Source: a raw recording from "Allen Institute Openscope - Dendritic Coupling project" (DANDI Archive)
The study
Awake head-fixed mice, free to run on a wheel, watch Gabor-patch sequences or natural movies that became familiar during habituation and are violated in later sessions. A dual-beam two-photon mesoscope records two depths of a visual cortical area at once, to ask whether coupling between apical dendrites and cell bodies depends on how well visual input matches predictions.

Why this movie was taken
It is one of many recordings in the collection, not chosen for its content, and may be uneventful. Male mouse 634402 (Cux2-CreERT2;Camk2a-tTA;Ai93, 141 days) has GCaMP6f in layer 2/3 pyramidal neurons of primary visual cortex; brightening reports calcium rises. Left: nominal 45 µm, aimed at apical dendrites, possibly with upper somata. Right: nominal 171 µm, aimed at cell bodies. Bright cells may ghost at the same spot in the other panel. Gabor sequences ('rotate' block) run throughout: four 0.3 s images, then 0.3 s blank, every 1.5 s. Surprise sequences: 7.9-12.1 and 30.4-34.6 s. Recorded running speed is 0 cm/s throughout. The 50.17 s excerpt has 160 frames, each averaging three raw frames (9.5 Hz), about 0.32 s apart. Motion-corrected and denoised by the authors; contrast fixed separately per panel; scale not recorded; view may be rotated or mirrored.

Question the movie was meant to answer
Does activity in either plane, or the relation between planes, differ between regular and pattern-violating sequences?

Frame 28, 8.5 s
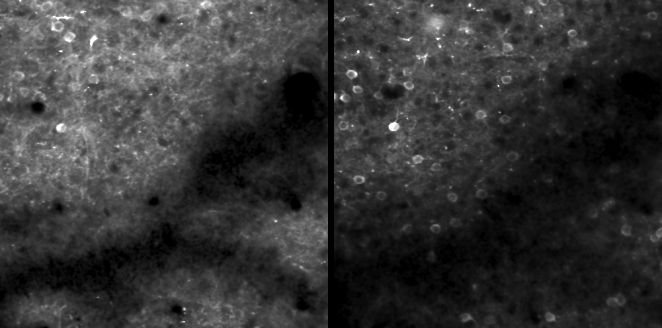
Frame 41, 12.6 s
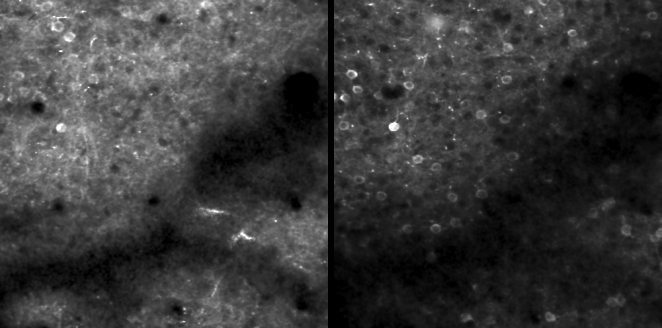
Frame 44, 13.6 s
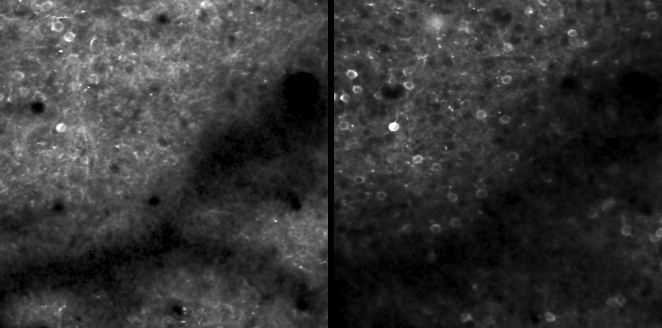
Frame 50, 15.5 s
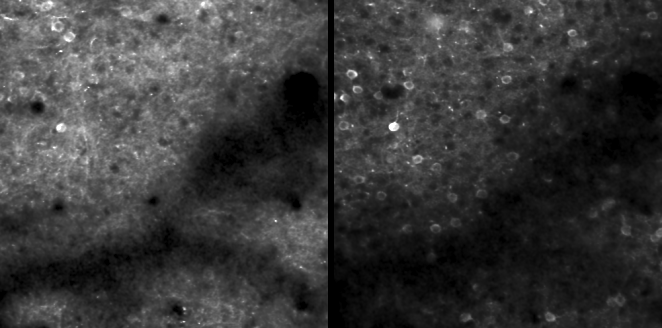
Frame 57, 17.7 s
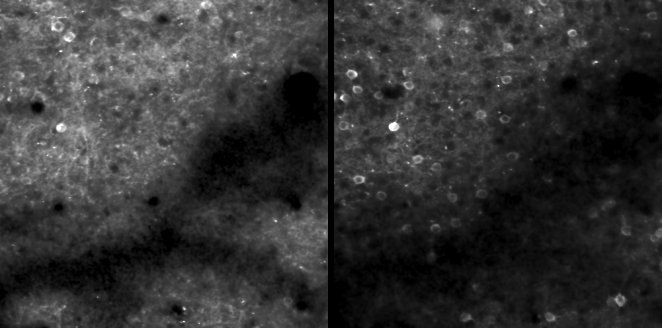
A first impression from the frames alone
Calcium spread from deep to apical branches of one probable neuron varies from burst to burst and once outlasts the deep signal. Seen in frames: deep branches flare at 6.9, 8.5, 10.7, 12.9, 14.5, 36.0, 38.5, 41.3 and 44.8 s. The differently shaped shallow processes rise strongly at 10.7, 41.3 and 44.8 s but barely at 12.9 and 14.5 s. At 45.1 s the curved process is still bright after most deep branch signal has gone. A ghost should keep a nearly fixed ratio to its source and fade with it. Inference: back-propagation into the apical tree is gated, or tuft input sometimes adds a local depolarisation. This bears directly on the coupling question, but the two bursts inside surprise sequences overlap the regular ones in ratio.

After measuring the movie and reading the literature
Each burst lights a neuron's branches differently
In what is probably one mouse visual-cortex neuron, nine bursts in 50 seconds each lit a different mix of branches, but branches within one imaging plane differed from each other about as much as shallow ones differed from deep ones.

Three tests this claim needs could not be run: a z-stack tracing the branches to one cell, undenoised 9.5 Hz traces over the whole session, and enough surprise bursts (2 of 9 here). A fourth, whether the late persistence survives in unclipped pixels, was run and came out mostly against it.

A radiating arbor around a blurred bright spot flares nine times. Seeds in either plane recover the same pieces, so one layer 2/3 neuron is the natural inference. In 2 of 9 bursts the shallow curved process is weak while the deep Y-shaped branch is strong, as the first reader said. Motion is at most 0.1 pixel and crosstalk 10-18%.

The persistence is weaker than described. At 45.1 s the curved core is 2.5 times the deep left branch, against 0.75-1.13 after six other bursts, and stands out against 5 of 8 deep branches. But it ranks only fifth among 77 branch-burst comparisons, below two deep cases of clear size, and in unclipped pixels it exceeds five earlier bursts for 1 of 9 deep branches. Clipping of the core at peak does not affect that late frame much, so a real but unremarkable excess is possible.

The interpretation needs changing. Ratios between branches vary beyond split-half pixel noise in 77 of 78 pairs, including 35 of 36 deep-deep pairs. Cross-plane pairs are not more variable than within-plane pairs in any of four versions (p 0.18-0.55). A separate plane test gave p = 0.078, so with nine bursts a modest depth effect remains possible. One shared profile still carries 87% of amplitude power: bursts are mostly global, with branch differences on top. All four shallow pieces match some deep branch best.

Could processing have made this? Averaging three raw frames can distort peaks, yet three-frame means give the same result (73-78 of 78 pairs). Denoising was done by the authors and cannot be undone; split halves share it. The 50 s excerpt limits bursts, not their inequality. Two correlated overlapping cells remain a rival at 0.14. Mechanism, whether impedance, inhibition or local input, is untested.

Of five other movies, only the same mouse's LM recording offered repeatedly active arbors, co-flaring unequally in few events.

The record reports no results, and the project's earlier paper used different cells per compartment. The nearest paper, PMC6821494, already describes mostly global events with local modulation, and a caption shows branch-specific persistence in a layer 2/3 neuron; PMC8979587 shows branch-specific failure of spike-evoked calcium in slices. What is left is one V1 example across two planes, useful mainly as a warning that one shallow-deep branch pair can mistake branch variation for uncoupling.

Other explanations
(1) Gated propagation specifically into the apical tree, or tuft depolarisation (first reader): 0.10. For: weak curved and beaded processes at 12.9 and 14.5 s; core excess at 45.1 s. Against: deep branches vary equally; plane tests do not separate; the persistence fails in unclipped pixels for 8 of 9 deep branches and is matched by a deep dot.
(2) Two or more cells with overlapping, correlated arbors: 0.14. For: R_farleft correlates only 0.3-0.6 with the shallow pieces; curved bottom pairs with the deep lower dot (0.84-0.90) but the lower dot correlates only 0.27-0.48 with several deep branches. Against: nine shared burst times and one radial pattern.
(3) Crosstalk, clipping, focus or the authors' denoising alone: 0.06. For: the core clips at the largest bursts, and the left-panel Y is partly ghost. Against: unclipped pixels still vary beyond split-half noise, ghost 0.10-0.18, no shift. Split halves share any denoising and background error, so denoising is not excluded.
(4) Surprise-driven coupling change: not testable. Only 8.5 and 10.7 s (2 of 9 bursts) fall in a surprise epoch; the second epoch has no burst.

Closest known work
Nearest: PMC6821494 (opened, passages; Kerlin 2019): soma plus dendrites of L2/3 neurons in awake mouse motor cortex. Most dendritic transients coincide with global events, and low independent activity does not preclude local amplitude modulation. Fig. 2-figure supplement 1A caption shows branch-specific persistence after a multi-branch event in an L2/3 neuron. Same: global events with branch differences. Differs: motor cortex, task, contiguous dendrite traced. Left as new: only the setting (V1, two planes at once) and the burst-by-burst count in one probable cell.
PMC8979587 (opened, passages): back-propagating spikes fail to evoke calcium in some L2/3 apical branches but not sisters, in vitro. Differs: stable branch property, not burst-to-burst change.
PMC6974354 (opened, passages): V1 L5, two-plane GCaMP; about 40% of somatic events attenuate towards the tuft, tuft siblings r = 0.92. Differs: layer 5, more uniform tuft.
PMC10860604 (opened, passages): same project; cites imperfect, context-dependent coupling; different cells per plane.
PMC9233502 (abstract only): L2/3 tuft versus basal plasticity, auditory cortex.

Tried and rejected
Pure ghost: rejected by ghost calibration on six deep cells and four shallow processes. Motion or focus jump at 45.1 s: none detected. Pixel noise as the source of unequal ratios: rejected by split halves. Peak timing within 0.32 s frames: three-frame means instead of peaks keep 73-78 of 78 pairs above split-half noise. Uniqueness of the 45.1 s persistence: rejected (fifth of 77). Deep-Y flare near 20.3 s as a local spike: a neighbouring cell at (134,30) and other spots are lit in the same frames, so not assigned. Blurred 'soma' as somatic reference: decay (tau 3-4 s) much slower than branches (about 0.2-0.7 s), steps do not scale with them, and out of focus. My rank-1 chi-square (1865 for 96 d.o.f.) used quiet noise only and is superseded by split halves.

